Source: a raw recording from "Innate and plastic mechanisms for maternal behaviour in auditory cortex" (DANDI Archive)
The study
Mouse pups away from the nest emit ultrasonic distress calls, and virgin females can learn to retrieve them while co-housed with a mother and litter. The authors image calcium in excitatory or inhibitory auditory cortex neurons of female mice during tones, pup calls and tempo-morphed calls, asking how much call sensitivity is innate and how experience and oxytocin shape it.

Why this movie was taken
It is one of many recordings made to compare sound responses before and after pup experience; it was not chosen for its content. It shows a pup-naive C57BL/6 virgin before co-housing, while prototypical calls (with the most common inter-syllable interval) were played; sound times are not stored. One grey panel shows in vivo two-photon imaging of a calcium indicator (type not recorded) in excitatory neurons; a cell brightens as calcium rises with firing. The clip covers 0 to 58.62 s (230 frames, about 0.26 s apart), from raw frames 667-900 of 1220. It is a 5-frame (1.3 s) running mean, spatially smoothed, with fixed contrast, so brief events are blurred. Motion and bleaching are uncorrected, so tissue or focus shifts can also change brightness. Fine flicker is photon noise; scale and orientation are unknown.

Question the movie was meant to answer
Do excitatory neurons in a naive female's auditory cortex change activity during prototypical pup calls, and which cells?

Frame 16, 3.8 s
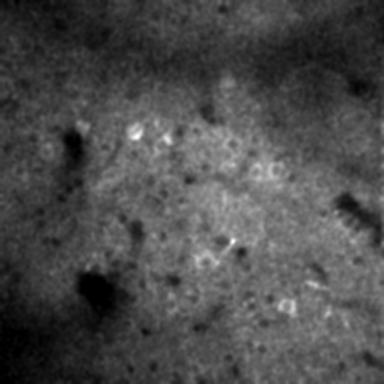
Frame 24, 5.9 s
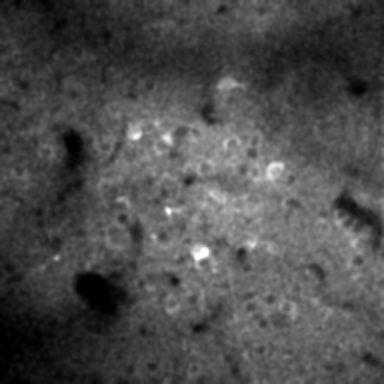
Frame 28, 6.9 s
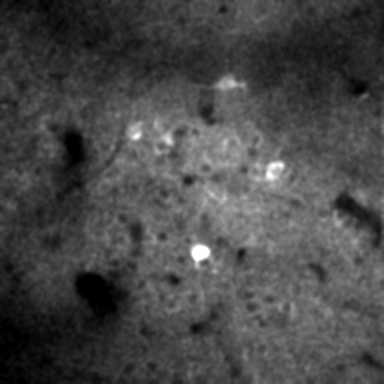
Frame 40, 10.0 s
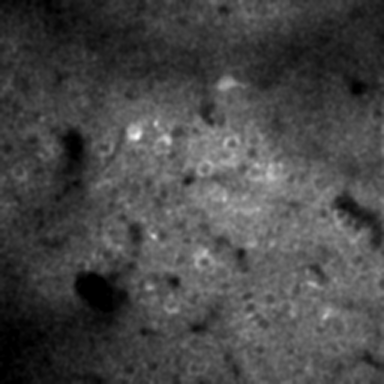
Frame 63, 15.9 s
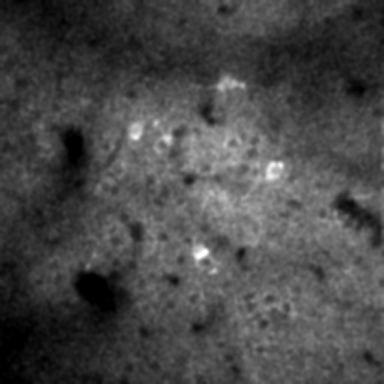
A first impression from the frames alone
A roughly 10.2 s timetable on which different cells take different turns. The notes report the left-hand neuron starting near 13.6, 23.6, 44.3 and 54.5 s, with one turn missed near 34 s. The two other expected turns are not empty: the neurites between the dark gaps and beside the curved vessel light near 3.3 s, and the neuron against the elongated vessel reaches half height near 33.8 s with the curved-vessel neurite and the branched profile. All six turns that fit in the clip therefore have an onset of some kind. Inference: a fixed-interval event (perhaps the call, whose times are lost) may recruit a different subset of cells each time, so the clock would be missed when a single cell or the field mean is examined. The match was chosen after seeing the data, events are frequent, and other bursts fall off the timetable, so chance is a serious alternative.

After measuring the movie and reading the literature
Hidden sound clock found; responders only partly change
Activity in this naive female mouse tends to rise on a fixed 10.24-second schedule that very probably marks the lost playback times of the pup calls, but four of the six turns share one cell and three different calls may have been played, so this does not show that one sound recruits new cells each time.

Tests that could not be run come first: the playback log and the full 1220 frames are missing, so that the clock is sound, and which call came on each turn, remain inferred.

The first reader suspected a timetable of about 10.2 s with different cells on each turn. The timetable is real; the second half is only partly right.

If a call is played every 40 raw frames, file lengths make sense: 1220 frames is 30 presentations plus half an interval, and 2020 is 50 plus half. At 3.90625 Hz, 40 frames is 10.24 s. Turns at multiples of 40 fall at 2.82, 13.06, 23.30, 33.54, 43.78 and 54.02 s. A blind detector finds an onset within about 0.75 s of 6 of 6. Of 842 period and offset combinations only four do so, all within two frames of this clock. Tissue between active profiles brightens too (p=0.004), without matching motion. Yet only 14 of 48 onsets are on the clock (p=0.057), and a burst-only test misses it (p=0.16). Most activity here is not clocked.

Other movies decide it, because their clips begin at unrelated raw frames. With phase fixed by this clip alone, brightness rises on the clock in the four other call movies jointly (p=0.0008), and in other mice alone (p=0.00125). Individually it is clear in 2 of 4 (NV54, NV120), weak in the second NV63 recording (p=0.16) and absent in NV37 (p=0.67). Forty frames is the best of 49 periods there. The tone recording does not follow it. With phase left free and the main clip removed the result is only p=0.057. Averaging over five frames cannot produce a shared 40-frame clock.

Do cells take different turns? The left-hand neuron answers 4 of 6 (turns 2, 3, 5, 6) at 0.4-0.75 s, often with the same partners; those maps correlate at 0.25-0.63, and at 0.10-0.32 without that cell. Turns 1 and 4 engage other neurites and a vessel-side neuron and match nothing. This is one repeating small ensemble with two exceptions. The session name lists three calls, so turns may differ because calls differed. Grouping every third turn gives the best map agreement of 15 groupings in both NV63 recordings, but not in NV54 or NV37. The cause is untested.

Sparse responses and changing ensembles to repeated sounds are established (PMC12685297; PMC2214813). The source paper could not be opened. What is new is a probable stimulus clock for these files, not a biological effect. Next: fold all 1220 frames on this clock and add the call order.

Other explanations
1. Chance match of frequent events to a post-hoc period. For: 34 of 48 onsets off the clock, p=0.057 for the onset count, burst test p=0.16, no locking in NV37. Against: 6 of 6 coverage almost unique to this clock, and the independent joint test in other movies p=0.0008. About 0.04.
2. Instrument artefact every 40 frames. Against: single cells rise at differing latencies, no motion at the phase, absent in NV37 and in the tone movie. About 0.02.
3. Intrinsic slow rhythm. Against: it would not share a raw-frame phase across mice. About 0.02.
4. For the changing subsets: three calls in rotation. For: pairing turns 1+4, 2+5, 3+6 gives the highest map agreement of 15 groupings in both NV63 call movies (p=0.067, the smallest possible; in main it holds without the left cell). Against: turns 1 and 4 correlate only 0.02; NV54 p=0.4, NV37 p=0.53. The order may be random. Undecided.
5. For the changing subsets: one sound recruiting different cells through trial-to-trial variability or brain state. Compatible; not separable from 4 without the log.
6. Off-clock activity landing in a window by chance, for profiles seen on one turn only. Quite possible for any one: y224x344 and y284x314 also fire off the clock.

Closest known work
Nearest: PMC12685297 (opened at matching passages): repeated presentation of the same sound activates differing ensembles in mouse auditory cortex. Same: two-photon, sparse, different cells per presentation. Differs: known sounds and times, not pup calls. Left as new: only the recovered clock for these files.
PMC2214813 (opened at matching passages): sounds typically drive high activity in under 5% of neurons in awake rat auditory cortex, with small dynamic subsets. Differs: electrophysiology, rat.
PMC11538960 (opened at matching passages): two-photon responses to ultrasonic calls in developing mice; no single-presentation subset result in what I read.
PMC8387235 (opened, no match for imaging terms): oxytocin and co-housing.
PMC5830453 (abstract only): responses to natural sounds can be sparse and vary between neighbours.

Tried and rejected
Went against the reading: burst-only Rayleigh test, not significant in any movie; main onset count 14 of 48 in windows, p=0.057; pooled onset counts with free phase, p=0.078 for five movies and 0.388 without main, with 39.5 frames rather than 40 the best period; free-phase brightness without main, p=0.057; onsets per turn in other call movies unremarkable in NV54 (11 of 40 offsets higher) and NV37 (20 of 40 higher), though top in NV120; NV37 not locked. 
Rejected: a phase of 20+40k, my first guess; a 20-frame tone clock anchored at raw 0 (strongest tone period 19.5-20 frames in a check, but phase rank 15 of 20). Fixed rotation of three calls: suggestive in NV63 only.
Could not be run: the reader's blind test over all 1220 raw frames, and comparison with a playback log.
Could excerpting or averaging have made it? A 5-frame running mean (3 in two movies) blurs onsets by about a second but cannot create a 40-frame period or align clips cut at unrelated raw frames. It can merge events and smear neighbouring light into the neuropil.

